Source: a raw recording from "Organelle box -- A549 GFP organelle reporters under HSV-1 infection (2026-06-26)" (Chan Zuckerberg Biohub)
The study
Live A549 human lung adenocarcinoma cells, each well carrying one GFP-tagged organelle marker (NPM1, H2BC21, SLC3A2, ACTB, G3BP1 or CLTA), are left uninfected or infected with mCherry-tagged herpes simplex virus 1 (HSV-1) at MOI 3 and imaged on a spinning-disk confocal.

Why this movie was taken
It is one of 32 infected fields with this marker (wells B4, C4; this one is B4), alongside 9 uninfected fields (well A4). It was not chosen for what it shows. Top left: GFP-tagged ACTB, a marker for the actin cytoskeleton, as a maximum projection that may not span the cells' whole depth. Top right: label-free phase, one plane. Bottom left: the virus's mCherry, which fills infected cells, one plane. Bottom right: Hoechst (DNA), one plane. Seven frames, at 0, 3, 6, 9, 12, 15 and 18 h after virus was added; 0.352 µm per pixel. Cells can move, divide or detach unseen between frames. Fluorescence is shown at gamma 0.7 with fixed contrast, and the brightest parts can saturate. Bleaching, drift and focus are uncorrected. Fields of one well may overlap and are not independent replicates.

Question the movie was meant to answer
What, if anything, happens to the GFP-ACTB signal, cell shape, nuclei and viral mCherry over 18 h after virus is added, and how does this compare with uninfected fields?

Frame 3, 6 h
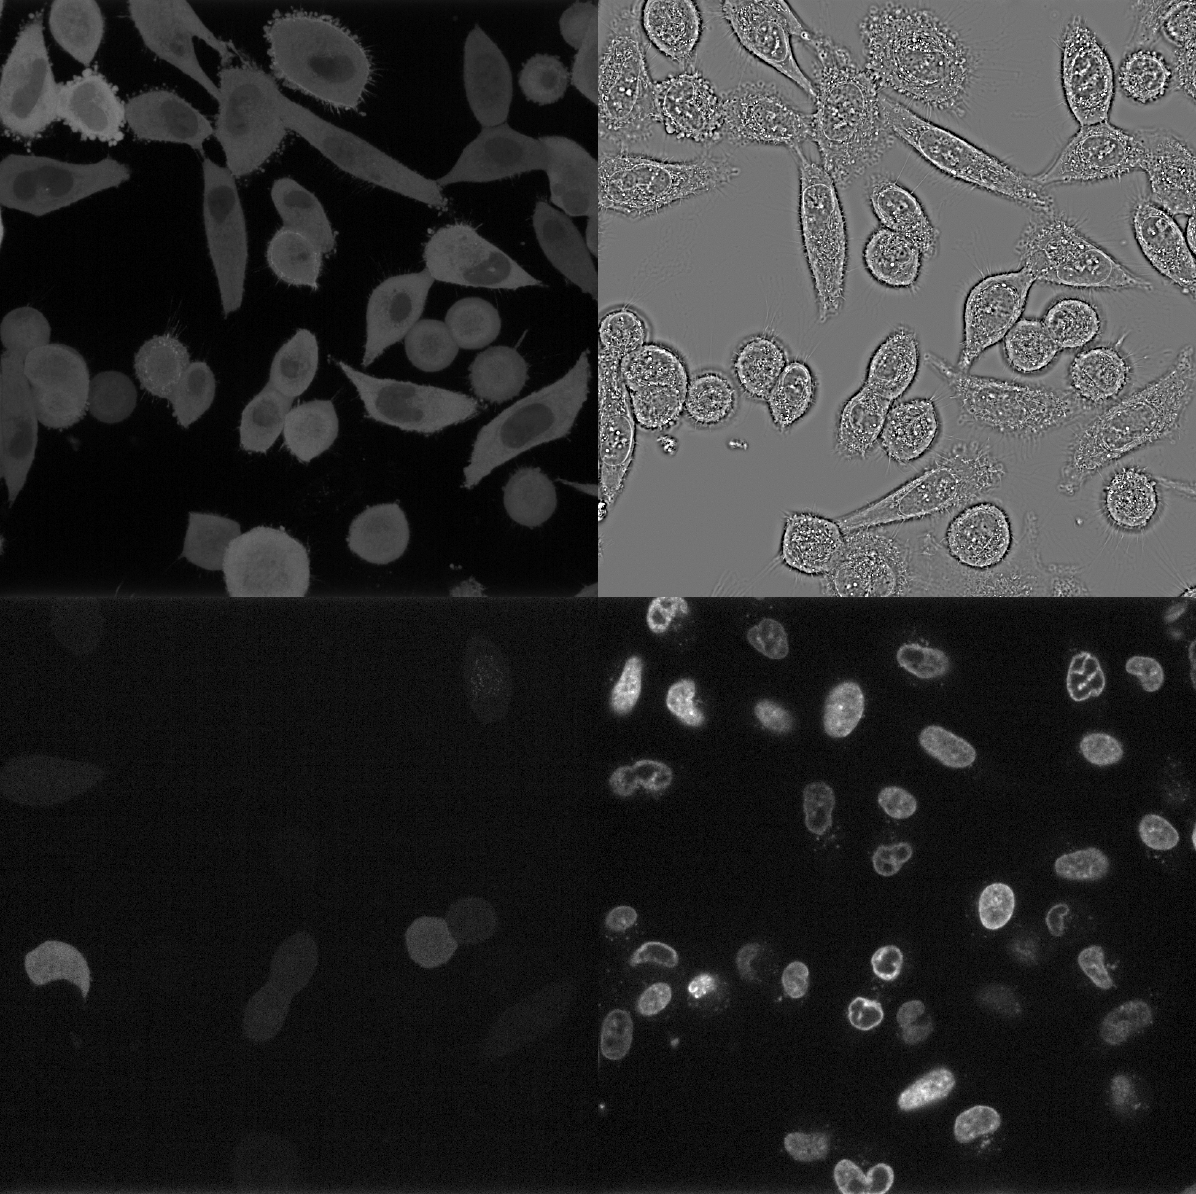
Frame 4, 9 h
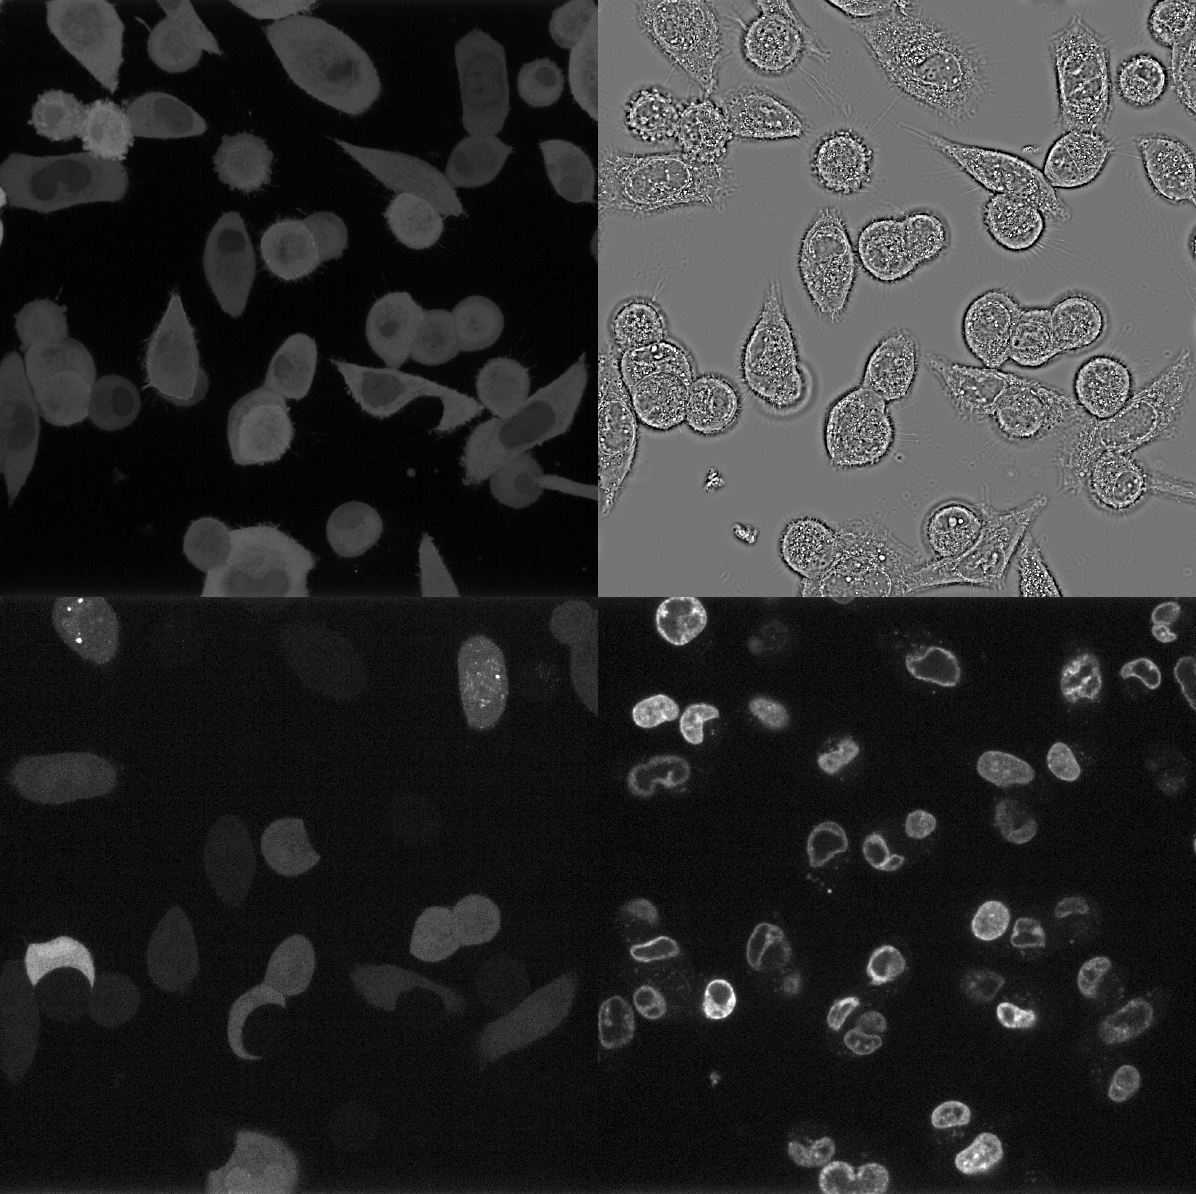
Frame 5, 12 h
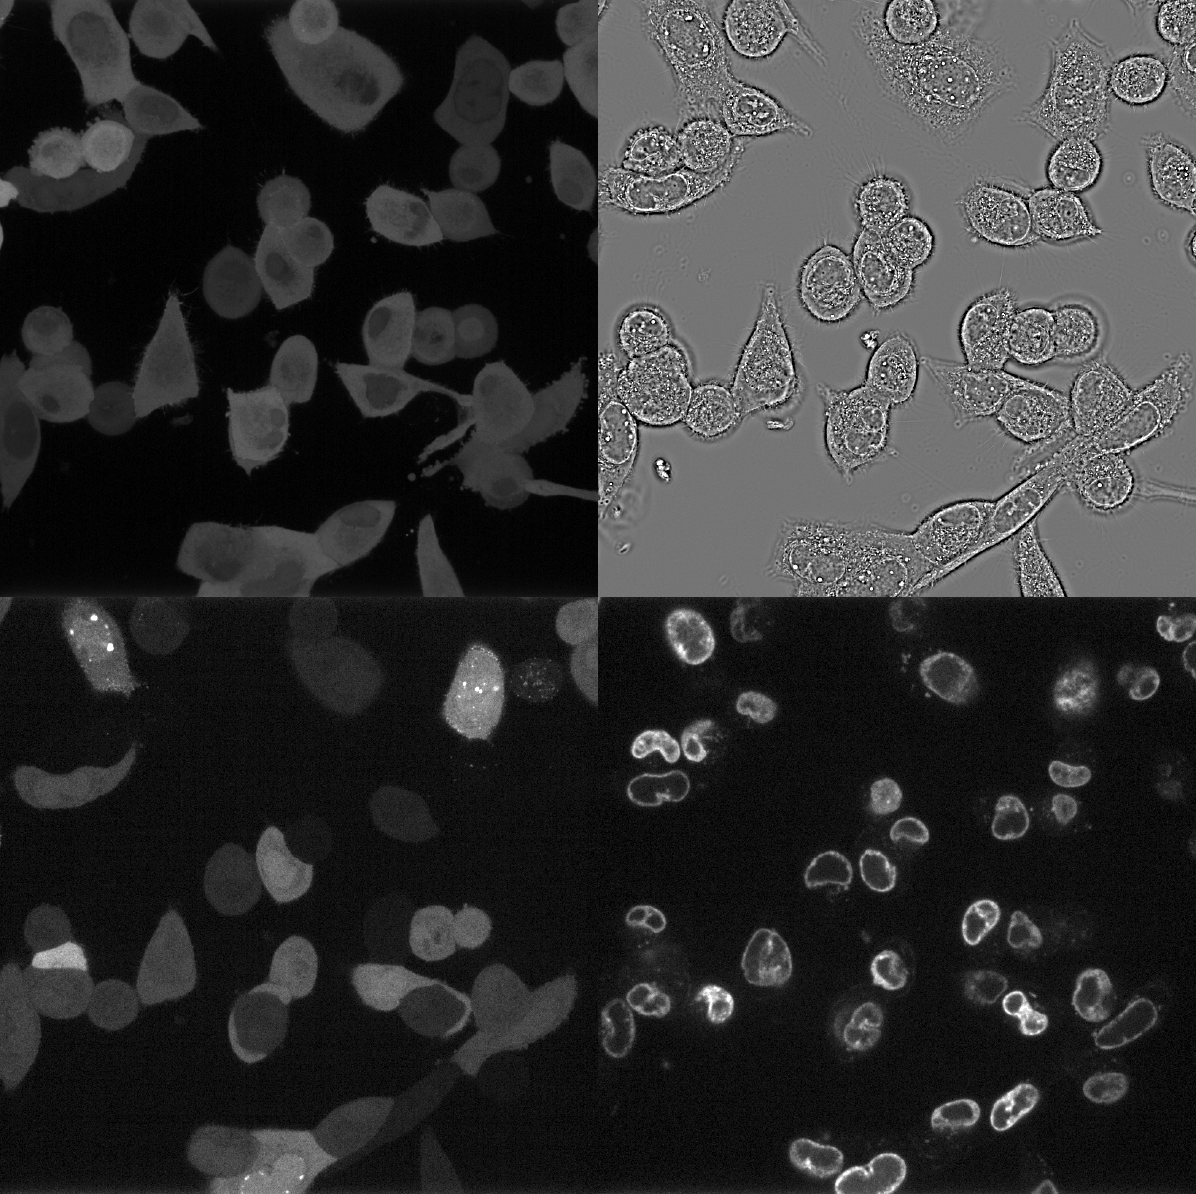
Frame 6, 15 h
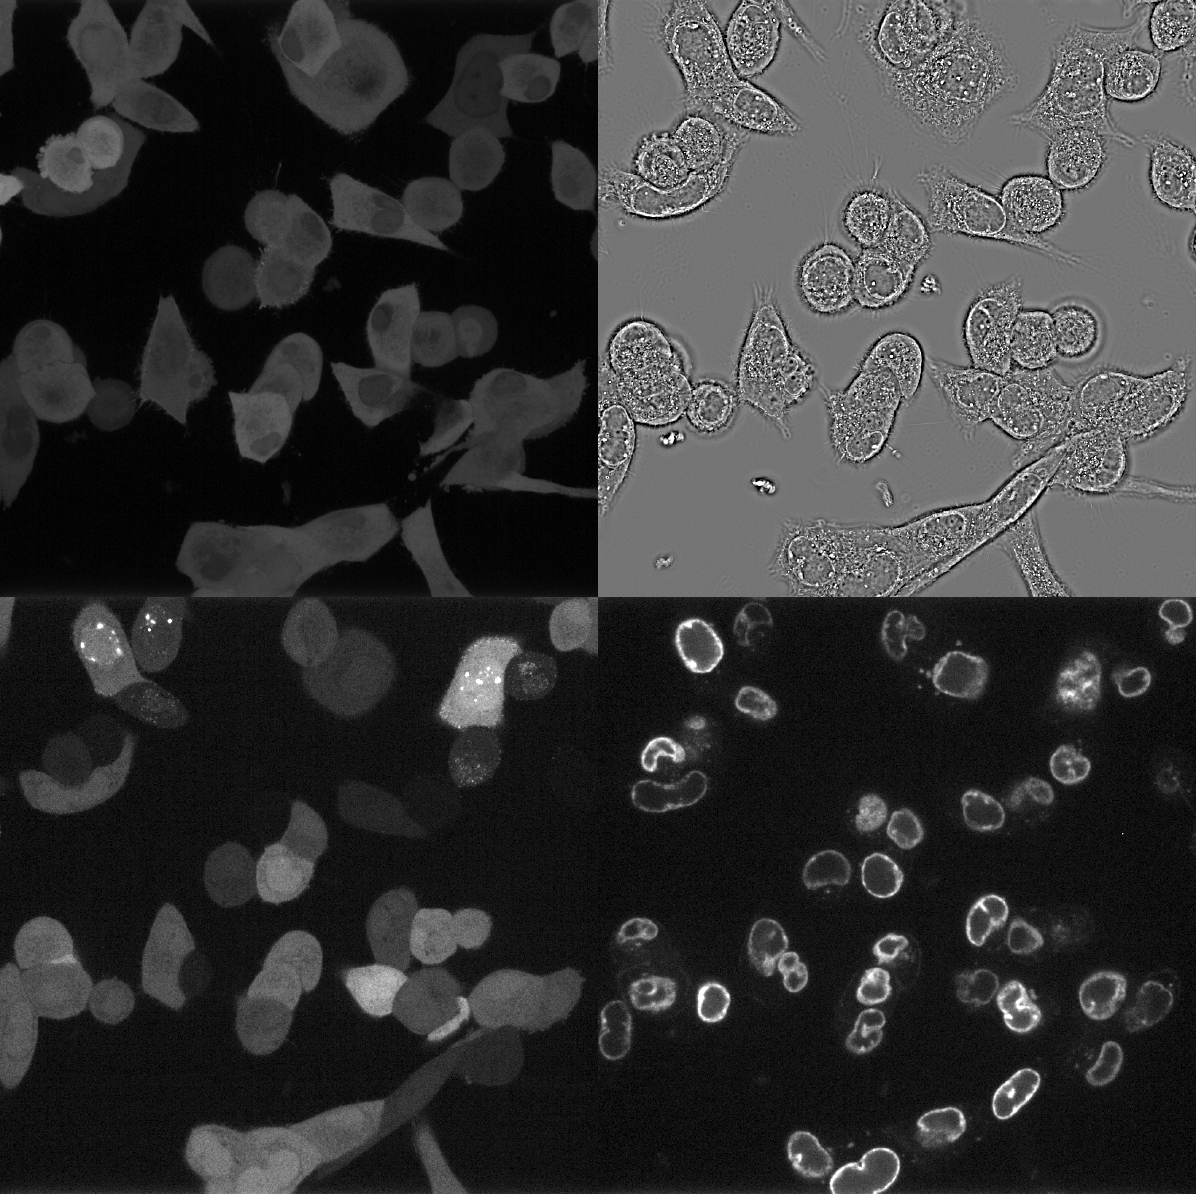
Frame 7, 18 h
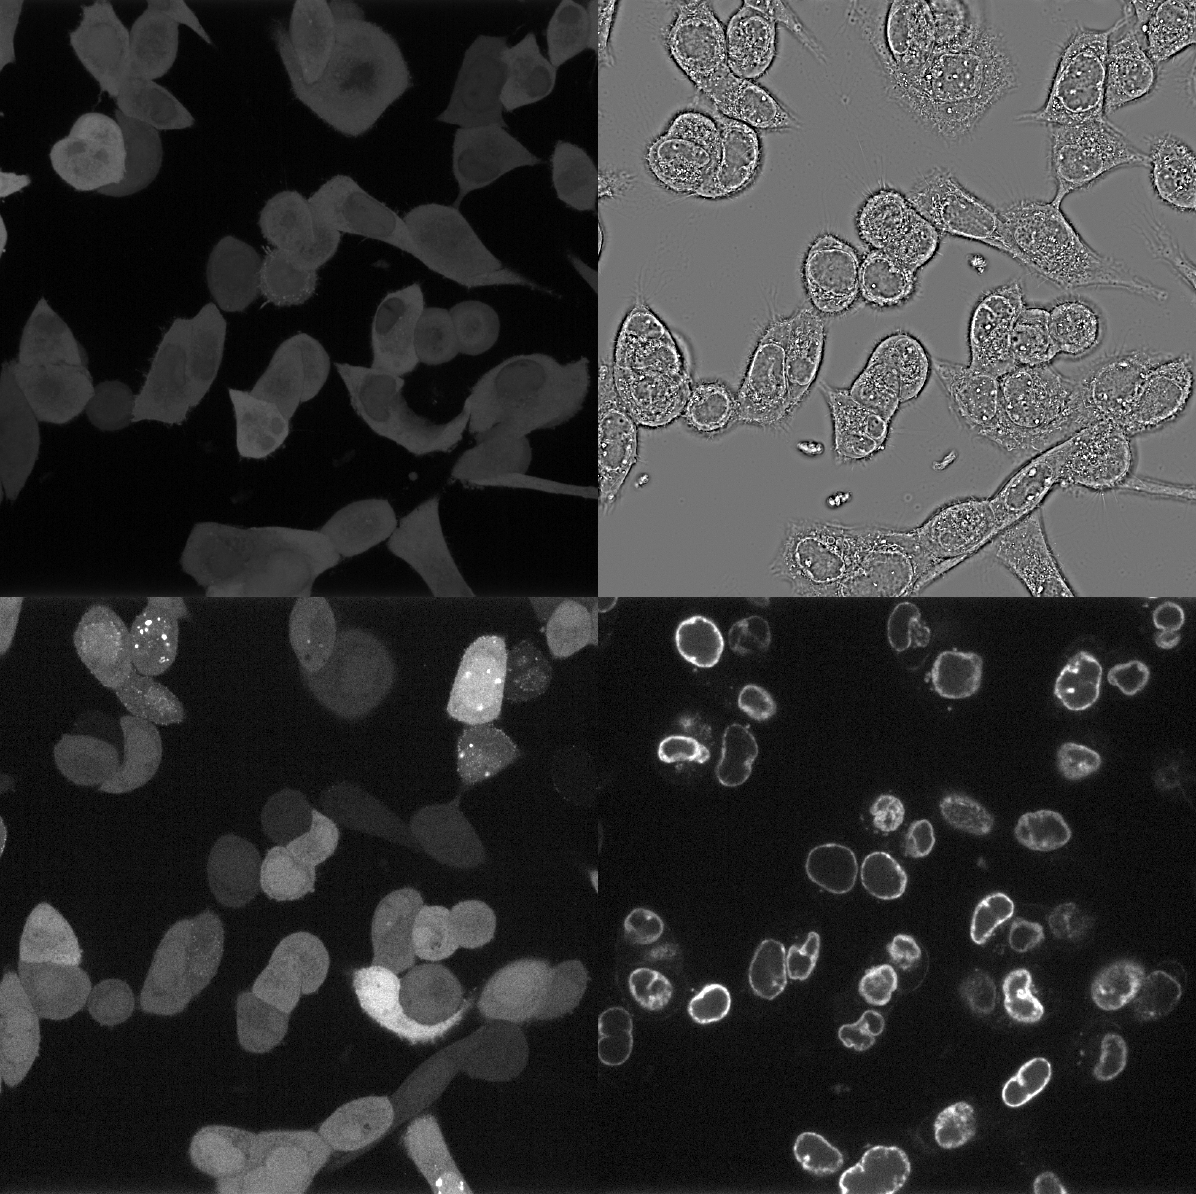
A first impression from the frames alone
MCherry puncta become fewer and more discrete, and occur in cells with little diffuse reporter. Fine puncta lie within the Hoechst outline of the upper-right cell at 6 h and resolve into fewer, brighter spots by 12-18 h. The round neighbour has puncta over very weak diffuse mCherry, which does not fit simple aggregation from abundant reporter. Coarsening could reflect fusion of nuclear reporter accumulations or of vesicles containing mCherry, which resists lysosomal degradation. The background says only that mCherry fills infected cells.

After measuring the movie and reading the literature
Viral mCherry spots resemble known capsid-protein clumps
In some herpes-infected cells the virus's red label forms spots that uninfected cells lack, and 94% of the brightest spots lie in the nucleus; they do not generally become fewer with time, and they resemble known clumps of fluorescently tagged virus-shell protein, although which protein carries the label here is not recorded.

The tests that would identify these spots cannot be run here: the tagged gene is not named, there is no capsid stain, and mCherry is a single plane.

The spots themselves are real. The main movie has 0-2 at 0-3 h, 31 at 6 h and 46-62 from 9 h; two uninfected fields never exceed two in 14 frames. From 9 to 18 h, 5 to 12 of 31-35 nuclei are punctate, against none in mock. All three other infected fields opened show them.

'Fewer' does not hold in general. Nuclear spot counts fall in 2 of 7 tracked cells and rise in 5. In the upper-right cell, 18 similar spots at 6 h give way to a few dominant ones, but its optical plane shifted, and the rescaling test is weak because its 9 h image, with 23 spots, also leaves only two. The brightest focus ends brighter in 5 of 7 cells, yet rises steadily in only one. Median spot size rises in 8 of 8, with a threshold bias. Fusion is untested.

Spots over weak diffuse signal do occur: 6 units in the round neighbour at 9 h against 333-489 in the spindle later. Punctate nuclei are the more diffuse-bright in 8 of 16 field-times, and diffuse level does not significantly predict puncta. Reporter abundance alone therefore does not explain them.

Location separates two classes. Bright spots lie within nuclear outlines in 392 of 419 detections, where area predicts about half; mid and faint spots do so in 258 of 507 and 112 of 262, no more than area predicts. Lysosomal mCherry is thus unlikely for the bright class and open for the rest. Edge specks are somewhat commoner in punctate than non-punctate cells, 13/34 against 9/51 at 12 h and 16/40 against 10/50 at 18 h, p 0.044 and 0.060, which is only suggestive.

Bright nuclear foci plus fainter spots elsewhere resemble FP-tagged VP26, which gives nuclear flecks, aggregates that depend on infection progress, and cytoplasmic and membrane puncta. Against this, the record says mCherry fills cells, many cells are diffuse-only, and spots were not excluded from chromatin in any of four fields, unlike VP26-mCherry capsids. A mixed stock or cleaved fusion could reconcile these, but is a guess. Punctate cells did not robustly cluster.

I put capsid-protein foci at about 65%. The nearest opened paper is PMC3432071; what remains new is only that punctate and diffuse-only cells coexist. The practical message is that this mCherry is not simply a cell filler.

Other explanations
1. Free mCherry concentrating in nuclear condensates (about 18%). FOR: record says it fills cells; diffuse-only cells. AGAINST: bright foci at very low diffuse level and no significant dependence on it.
2. Lysosomal or vesicular mCherry as the main source (about 10%). FOR: mid and faint spots are 51% and 43% nuclear, no more than area predicts, so many may be cytoplasmic vesicles. AGAINST for the bright class: 392 of 419 in nuclear outlines; a single plane cannot fully exclude overlap. Both kinds may coexist.
3. A different tagged viral protein, for example tegument or a glycoprotein (about 5%). Glycoprotein C-mCherry appears juxtanuclear then at the membrane, which fits the bright nuclear spots poorly.
4. Autofluorescence, bleed-through or noise (about 2%). AGAINST: 0-2 spots in all mock frames.
5. For the apparent fall only: plane change, saturation and rising diffuse signal. Likely contributes in the upper-right and upper-left cells.
6. Local spread of a spot-forming variant: 13 of 15 permutation settings p 0.18-0.80, two at 15 h p 0.025-0.027 uncorrected. Not supported.

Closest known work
PMC3432071 (opened in passages), the nearest: HSV-1 FP-VP26 forms small nuclear flecks and large nuclear aggregates that depend on fluorescent protein, tag position, cell type and infection progress. Same: nuclear foci in infected cells. Differs: tag known; no diffuse-only population in the passages read.
PMC4664988 (opened in passages): review; smallest nuclear puncta are individual capsids, assemblons are dead-end capsid-protein aggregates, also with wild-type virus.
PMC8673650 (opened in passages): live HSV-1 VP26-mCherry with Hoechst on a spinning disk; capsids concentrate in chromatin-poor regions and detected capsids nearly double from 4 to 8 h. Our spots showed no chromatin exclusion.
PMC5977239 (opened in passages): HSV-2 VP26-mNeonGreen, nuclear, cytoplasmic and membrane puncta; notes aggregates with earlier monomeric tags and reversion to non-fluorescent virus.
PMC7948757 (opened in passages): ICP0-eYFP/gC-mCherry virus; gC pattern differs.
PMC3116869 (abstract only): PRV VP26-mRFP accumulates in nuclei while a separate reporter fills the cell.
LEFT AS NEW: only the coexistence of punctate and diffuse-only cells in one preparation, which construct details might explain.

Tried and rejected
Noise/autofluorescence: rejected by 2 mock fields. General decline in number: against in 5 of 7 cells. Steady brightening: only 1 of 7 cells. Chromatin exclusion: not found in 4 of 4 fields. Abundance-driven puncta: no significant correlation. Neighbour clustering: not robust. Edge counts per clump merged cells; replaced by the per-cell test, borderline.
DATA PROCESSING: mCherry is one plane, not a projection, so plane shifts can create or remove spots and change counts; no averaging over time was applied. Gamma was inverted, but downscaling, fixed contrast and saturation limit amplitudes and sizes. None of these yields spots in mock. Nuclear masks can merge or include cytoplasm between touching nuclei; tracking was by hand over 3 h gaps and cells were chosen because they had spots.

